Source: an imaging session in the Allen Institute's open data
# VIP cells in visual cortex respond more to a picture the longer it has been away

A mouse trained to lick whenever a flashing picture changed was given eight pictures it had never seen, and it all but ignored the job. It answered one of 346 changes, earned one drop of water, and spent the hour running. The session therefore shows what exposure does to a cortical circuit with almost no reward or licking mixed in.

The cells on view were inhibitory neurons of primary visual cortex that make vasoactive intestinal peptide (VIP). They responded strongly to each picture at its debut and about half as strongly at its next turn. After that, their response depended on how long a picture had been away. One that returned within 15 seconds drew no more than an ordinary repeat, and one that had been gone for over two minutes drew about three times as much. Meanwhile the cells slowly took up a second activity, rising when the screen stayed blank.

## The circuit and the experiment

Other work has established that VIP cells mainly inhibit somatostatin cells, which in turn inhibit the dendrites of excitatory pyramidal cells. Active VIP cells can thus release a brake on the local circuit. They receive feedback from frontal cortex and cholinergic input, and they tend to be active during running and arousal. In this task, new images drive them, whereas images seen for weeks suppress them and leave them ramping up when a flash is omitted (Garrett and colleagues, eLife, 2020, which also reviews the wiring). That study left open how quickly one mode gives way to the other.

Here 22 VIP cells were imaged 175 micrometres deep, in layer 2/3 of a 138-day-old male mouse, using the calcium indicator GCaMP6f. An image flashed for a quarter of a second every three quarters of a second. It repeated in a series of about 13 flashes, and then another image took over. Over the hour, 188 flashes were left out. Five minutes of grey screen came before and after, and a five-minute film closed the session.

The mouse was awake and active. It ran 80% of the time, and its average speed was 28 cm/s. It slowed by 3.6 cm/s after image changes, more than chance allows, so at least some changes reached its behaviour.

Activity is given as the percentage rise in fluorescence above a cell's resting level (ΔF/F). A "response" is the further rise that one flash produces, averaged over all 22 cells unless stated otherwise. Figures after ± are standard errors. All measurements come from this one session.

## The response to a new image halves by its second series

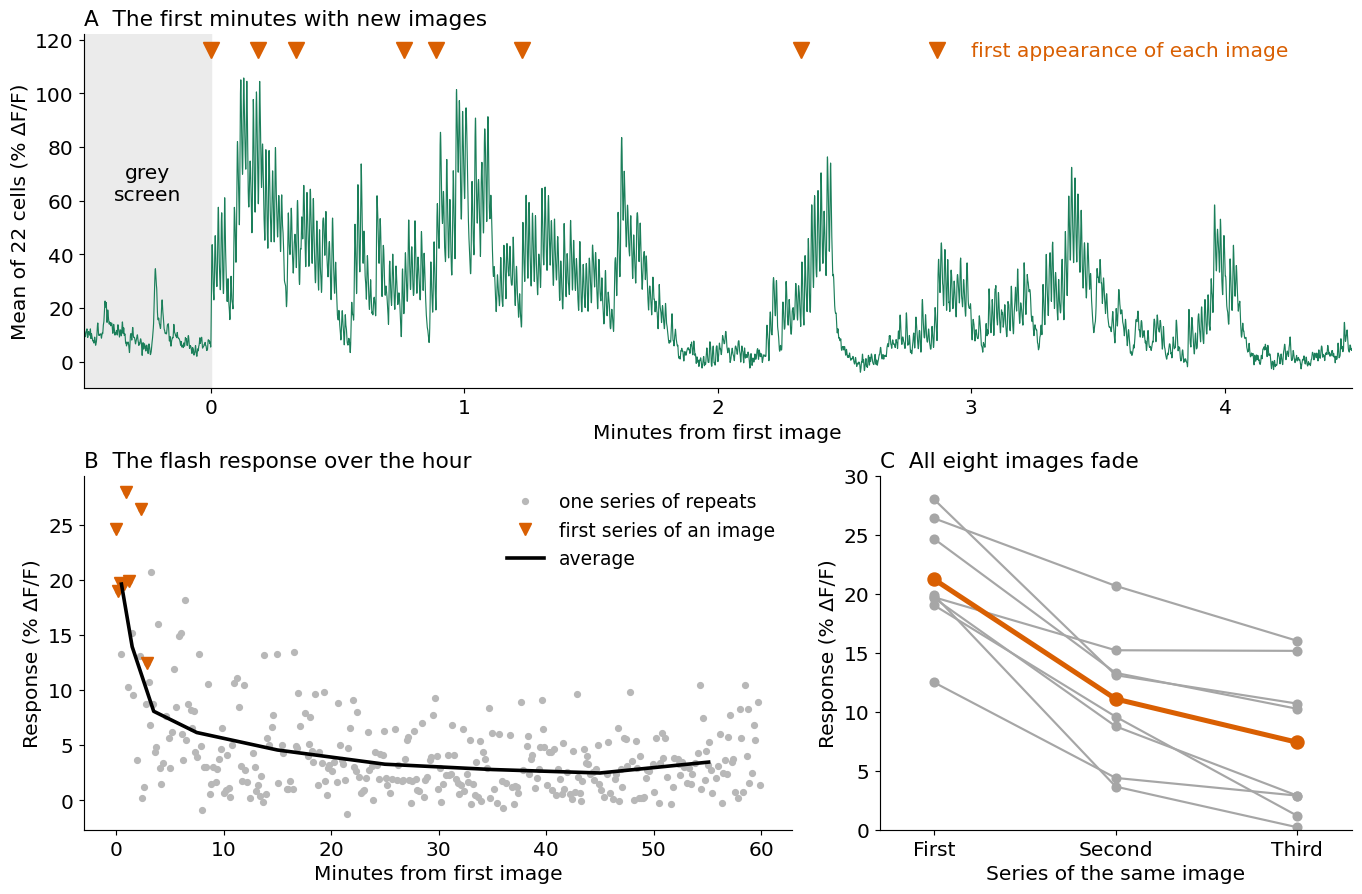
*Mean activity as the images begin (A), the response across the hour (B), and the first three series of each image (C; grey lines are single images, orange is their mean).*

Flashes excited 21 of the 22 cells. The signal began to rise 80 to 100 milliseconds after image onset and peaked near 300 milliseconds. This much is expected of VIP cells facing new images, but the strong response was short-lived. It averaged 19.6% in the first minute, 8.1% in minutes two to five, and 2.9% in the last half hour, a fall of 85%. Every cell declined. The most resistant kept 45% of its opening response, and one went from weak excitation to suppression.

Much of the loss belonged to individual pictures. An image's first series, only 9 to 17 flashes long, drew a response of 21.2%. Its second series drew 11.1% and its third 7.4%, and all eight images fell from first to second. On average, little of this happened during the debut itself, whose last three flashes drew only about a tenth less than its first three. The loss showed when the picture came back.

Two images happened not to appear until the third minute, when series of already-seen images were averaging 6.8%. The newcomers drew 26.4% and 12.5%, though the first of them proved the most effective picture of the set. The cells could still respond vigorously to something new.

Fading of the indicator does not explain the decline. Resting fluorescence fell by only 5% in the typical cell, or about 15% when measured above the surrounding glow, and 17 cells reached higher peaks in the last quarter hour of recording than in the first two minutes of images. The fall was as steep at matched running speeds. The pupil widened by about a quarter over the hour, which argues against drowsiness. General excitement at the start of the task may still have added to the first minute, since there were no familiar images for comparison.

A decline that spares unseen pictures probably arises in pathways that tell pictures apart, such as the excitatory cells that feed VIP cells or the synapses they make. It needed no reward: most of it was over before the only drop of water arrived, 16 minutes in.

## The response recovers over about a minute of absence

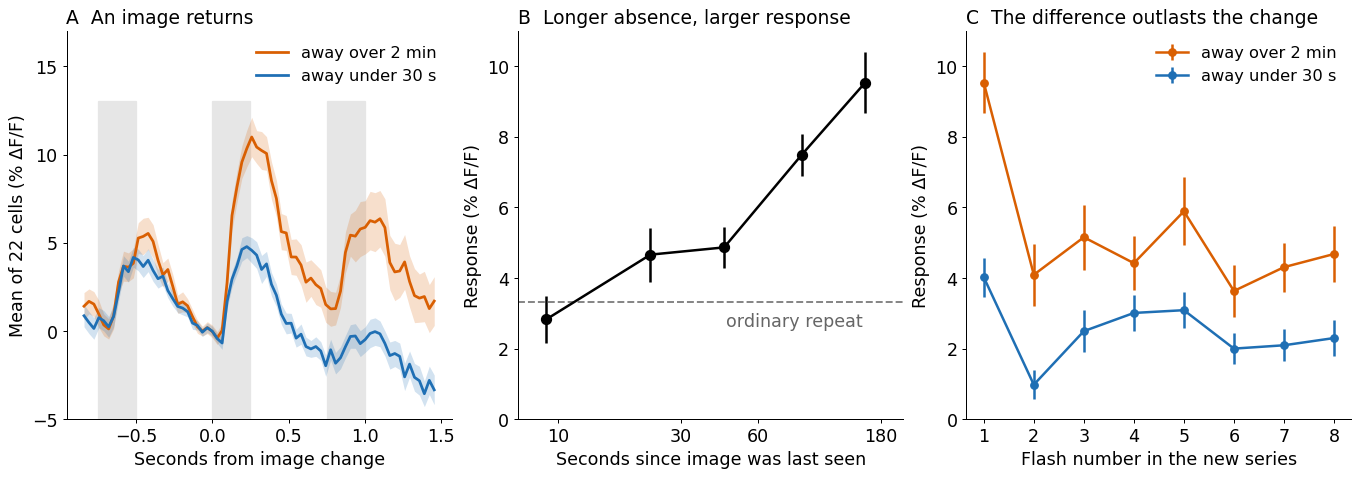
*Responses to a returning image, grouped by how long it had been away. Grey bars mark flashes; bands and error bars are standard errors.*

After the first five minutes, the first flash of a new series drew 6.3% on average, against 3.3% for an ordinary repeat. It would be natural to call the cells change detectors. But the 318 changes behind that average were far from equal. An image last seen less than 15 seconds earlier drew 2.8 ± 0.7%, although it differed from the picture just before it. After 15 to 60 seconds away the response was nearly 5%, and after one to two minutes it was 7.5%. After more than two minutes it reached 9.5 ± 0.9%.

Each doubling of the absence added 1.7 ± 0.2 percentage points. The trend was positive in all 22 cells and individually reliable in 19. It held for all eight images and in both halves of the session. Recovery had a time constant of roughly 65 seconds, though anything from about 30 to 180 seconds fits. On held-out changes, length of absence predicted 11% of the variation in response, close to the 14% predicted by which picture was shown.

The effect remained after allowing for running, pupil size, time in the session and the preceding picture, and after subtracting the glow of surrounding tissue. It was missing from the flash just before the change, so the cells were not simply in a more excitable state. It appeared by 130 milliseconds after the image came on. It also outlasted the change: flashes four to eight of a series drew nearly 5% after absences of over two minutes and about 2.5% after those under 30 seconds.

There are limits to this reading. Elapsed time and the number of intervening pictures rose together almost perfectly, so the trace could fade with time or be overwritten by other images. The effect was weaker and uncertain in the 57 changes during which the mouse was nearly still. The mouse's own slowing did not reliably depend on the length of absence.

Recovery was also incomplete. In the last half hour, an image away for over two minutes drew 8.2%, whereas the first flash of a never-seen image had drawn about 27%. The circuit seems to hold two traces of a picture, one that fades in a minute or so and one that builds up and lasts.

The likely basis of the shorter trace is adaptation in image-selective inputs. VIP cells that pool many such inputs would respond in proportion to how rested those inputs are. A published model solves this task with depressing synapses that recover with a time constant of 1.5 seconds (Hu and colleagues, PLoS Computational Biology, 2021). The recovery seen here is tens of times slower and calls for an additional process. One guess at its use is that VIP cells lift dendritic inhibition most for the things the animal has seen least recently.

## A dip follows the change

The response did not decline smoothly within a series. The second flash drew only 2.2%, and flashes four to eight rebounded to 3.8%. Some of that dip could be calcium from a large first response still draining away. Yet it was plain after images that had been away for under 30 seconds, whose first response was small. Across all changes, detected calcium events were also only half as frequent on the second flash as on flashes four to eight. The dip survived allowing for the mouse's slowing.

After the short absences, overall activity around the second flash sank 3.3 ± 0.7 points below its level of 11.4% before the change, against 0.1 across ordinary repeats. Much of this drop outlasted the dip, however. Activity was still 2.6 ± 1.3 points down on flashes four to eight, as expected if a recently seen picture simply drives the cells less than the one it replaced.

The dip itself suggests that a change delivers two things to VIP cells: fast excitation scaled by the image's absence, and a brief suppression about a second later. Somatostatin cells are known to inhibit VIP cells in return and could supply it. That is a guess, since none were recorded, and a brief loss of excitation would look the same.

## A ramp during missing flashes emerges within the hour

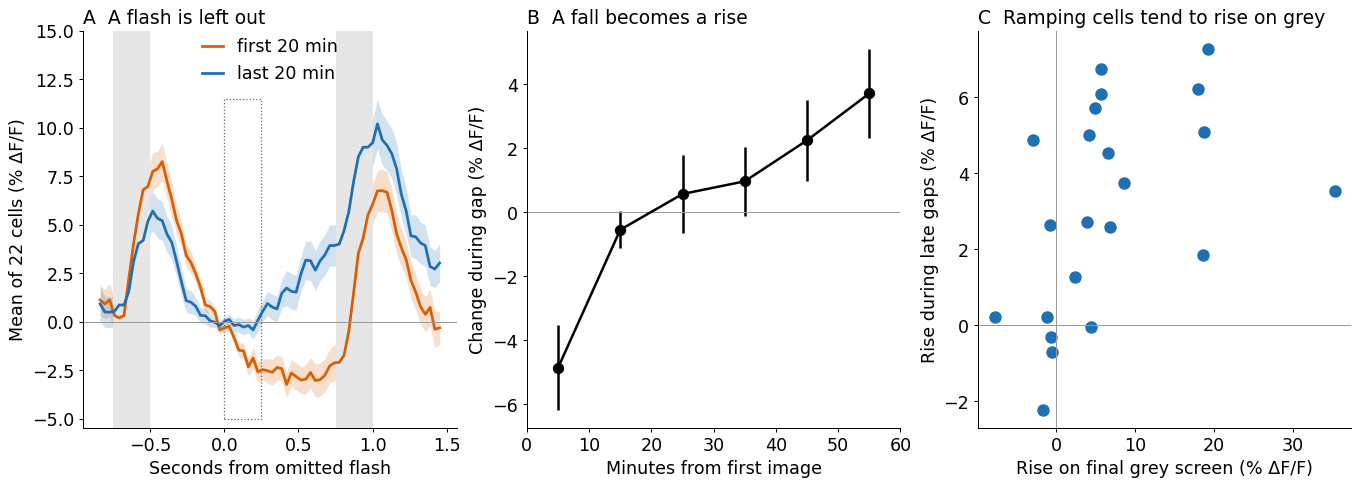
*Activity around an omitted flash (A; the dotted box marks the missing image), its growth over the session (B), and each cell's late ramp against its rise on the final grey screen (C).*

In the first 20 minutes, an omitted flash left the cells quiet. Their signal fell by 2.8 ± 0.8 points during the gap, and no cell rose reliably. In the last 20 minutes the signal climbed by 2.8 ± 0.9 points, and eight cells rose reliably. All 22 shifted in that direction. The late ramp started about a quarter of a second after the flash was due and continued until the next one came.

The early fall partly reflects calcium decaying after large responses, but the late rise was new activity. Detected calcium events in the gap went from 0.015 to 0.13 per cell per second. In the matching interval after ordinary flashes they stayed near 0.026. The late ramp looked similar whether the mouse ran or stood, though it stood for only 16 of these gaps. The ramp was intermittent, exceeding five points on 32% of late omissions, compared with 3% of early ones.

One hour thus carried the cells part of the way to the mode known from familiar images. They did not get all the way, because 20 of them were still excited by flashes in the last half hour.

The ramp need not be a signal of violated expectation. When the images ended, mean activity rose from 12% in the last ten minutes of the task to 19% on the grey screen, with little change in pupil size. It stayed raised for five minutes, with repeated surges, long after any flash could be expected. The cells that ramped most in late gaps tended to rise most on grey (rank correlation 0.57). Before the task, the same grey screen had produced about 12% and half as many calcium events. That comparison across an hour is less secure, since raw brightness was higher afterwards in only 13 of the 22 cells.

One possibility is that a background drive to the cells grew over the hour, which the stream of flashes held down and a pause uncovered. This would fit electrical recordings in the same task, in which visual cortical firing ramps straight through the moment of omission without marking it (Nitzan and Buzsáki, Science Advances, 2025). Whether the ramp came from familiarity or from slowly mounting arousal is unresolved. The trend survived allowing for pupil size, but the pupil grew along with exposure.

## The cells favour the same few pictures, and keep their preferences

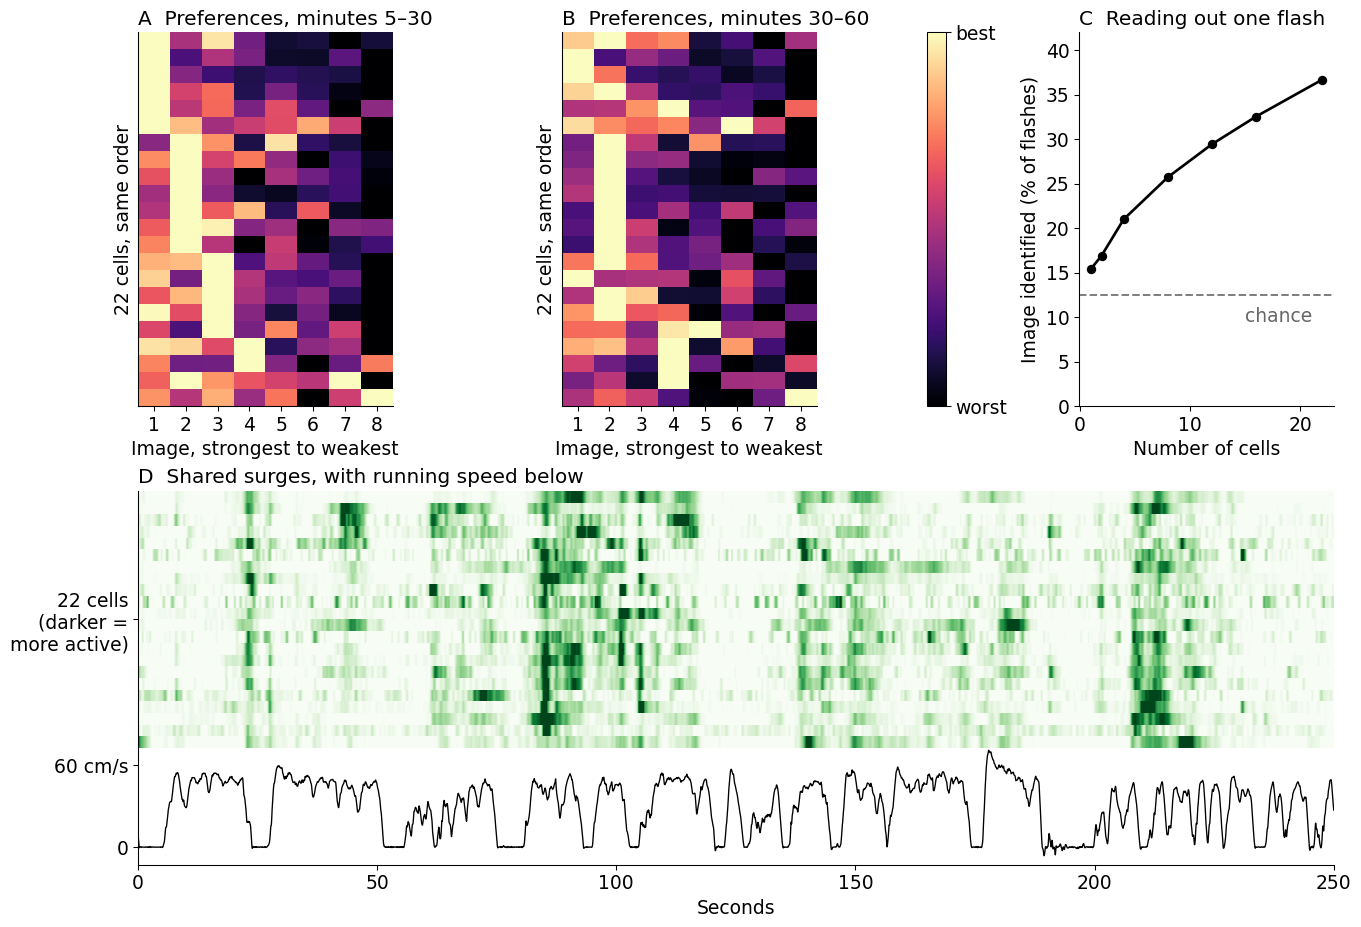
*Each cell's responses to the eight images, scaled from its worst to its best, early (A) and late (B). Identification of the image on held-out flashes (C). About four minutes of activity from mid-session (D).*

All 22 cells responded more to some images than to others, and they tended to agree. Sixteen preferred one of the same two pictures. A little screen light leaked into the recording, and the count was 13 when activity was measured after the image had gone off. The most effective image drew 6.4% from the population and the least effective 1.5%.

These preferences survived the fading. A typical cell's profile across the eight images correlated at 0.85 between minutes 5 to 30 and the last half hour. Random halves of the same data gave 0.89, so there was little sign of drift. Only 12 cells kept exactly the same favourite, but random halves gave just 14, because the leading images were often close.

One cell identified the image on 15% of single flashes, where chance is 12.5%. Eight cells reached 26% and all 22 reached 37%, with no plateau in sight. Averaging over a whole series raised this to 75%. Accuracy barely moved across the three thirds of the session (38%, 36% and 36%). Activity measured after the image had gone off, free of leaked light, still gave 30%. At that moment the surrounding glow, presumably from other VIP dendrites and axons, gave 20%, so part of this information is common to the neighbourhood.

Broad, shared preferences are what one would expect if each VIP cell sums many nearby excitatory cells that view the same part of the screen. Such pooling would also suit them to report the recency of any picture.

## Running explains little of the largest surges

Running raised mean activity from 7.0% to 12.7%, reliably so in 15 cells. One cell distinguished running from standing about 60% of the time, and all 22 did so 78% of the time, against a chance level of 50%. Faster was not better, however. The flash response was 2.6% at rest, 4.7% at 10 to 30 cm/s, and only 2.9% above 45 cm/s.

The most conspicuous events were surges, lasting seconds, that swept up many cells together. Some long, fast runs passed without one. Running and pupil size together predicted only 5% of the flash-to-flash variation in mean activity. Adding the stimuli and brain motion brought this to 26%.

In what remained, all 231 pairs of cells were positively correlated, with a median of 0.36. Stray light from neighbours cannot be the whole cause. The median was still 0.29 after full subtraction of the surrounding glow, and cells over 200 micrometres apart correlated at 0.28. The shared state also mattered for vision. When half of the cells were unusually active, the other half answered the next flash twice as strongly as when they were unusually quiet (4.8% against 2.4%).

A common input, perhaps cholinergic or from higher cortex, could set this gain. Mutual inhibition with somatostatin cells could amplify small pushes into surges. Both are conjectures, and unmeasured face or body movements might account for some of it. In a mouse that ran most of the time, speed and pupil may also have had little left to reveal about its state.

## What carries beyond this mouse

These are 22 active cells from one plane in one animal, and a few may be dendrites or parts of the same cell. A mouse working for water might sustain its responses for longer. Within those limits, the response of VIP cells to new images had distinct parts: a debut response that had halved by the picture's next turn, a picture-specific recovery over about a minute, and a rise during missing flashes that grew over tens of minutes. The recovery is the firmest of these, because it was tested hundreds of times. It predicts that stretching the blank time between two showings of a picture, with no other pictures in between, would restore the response if the trace fades with time alone.

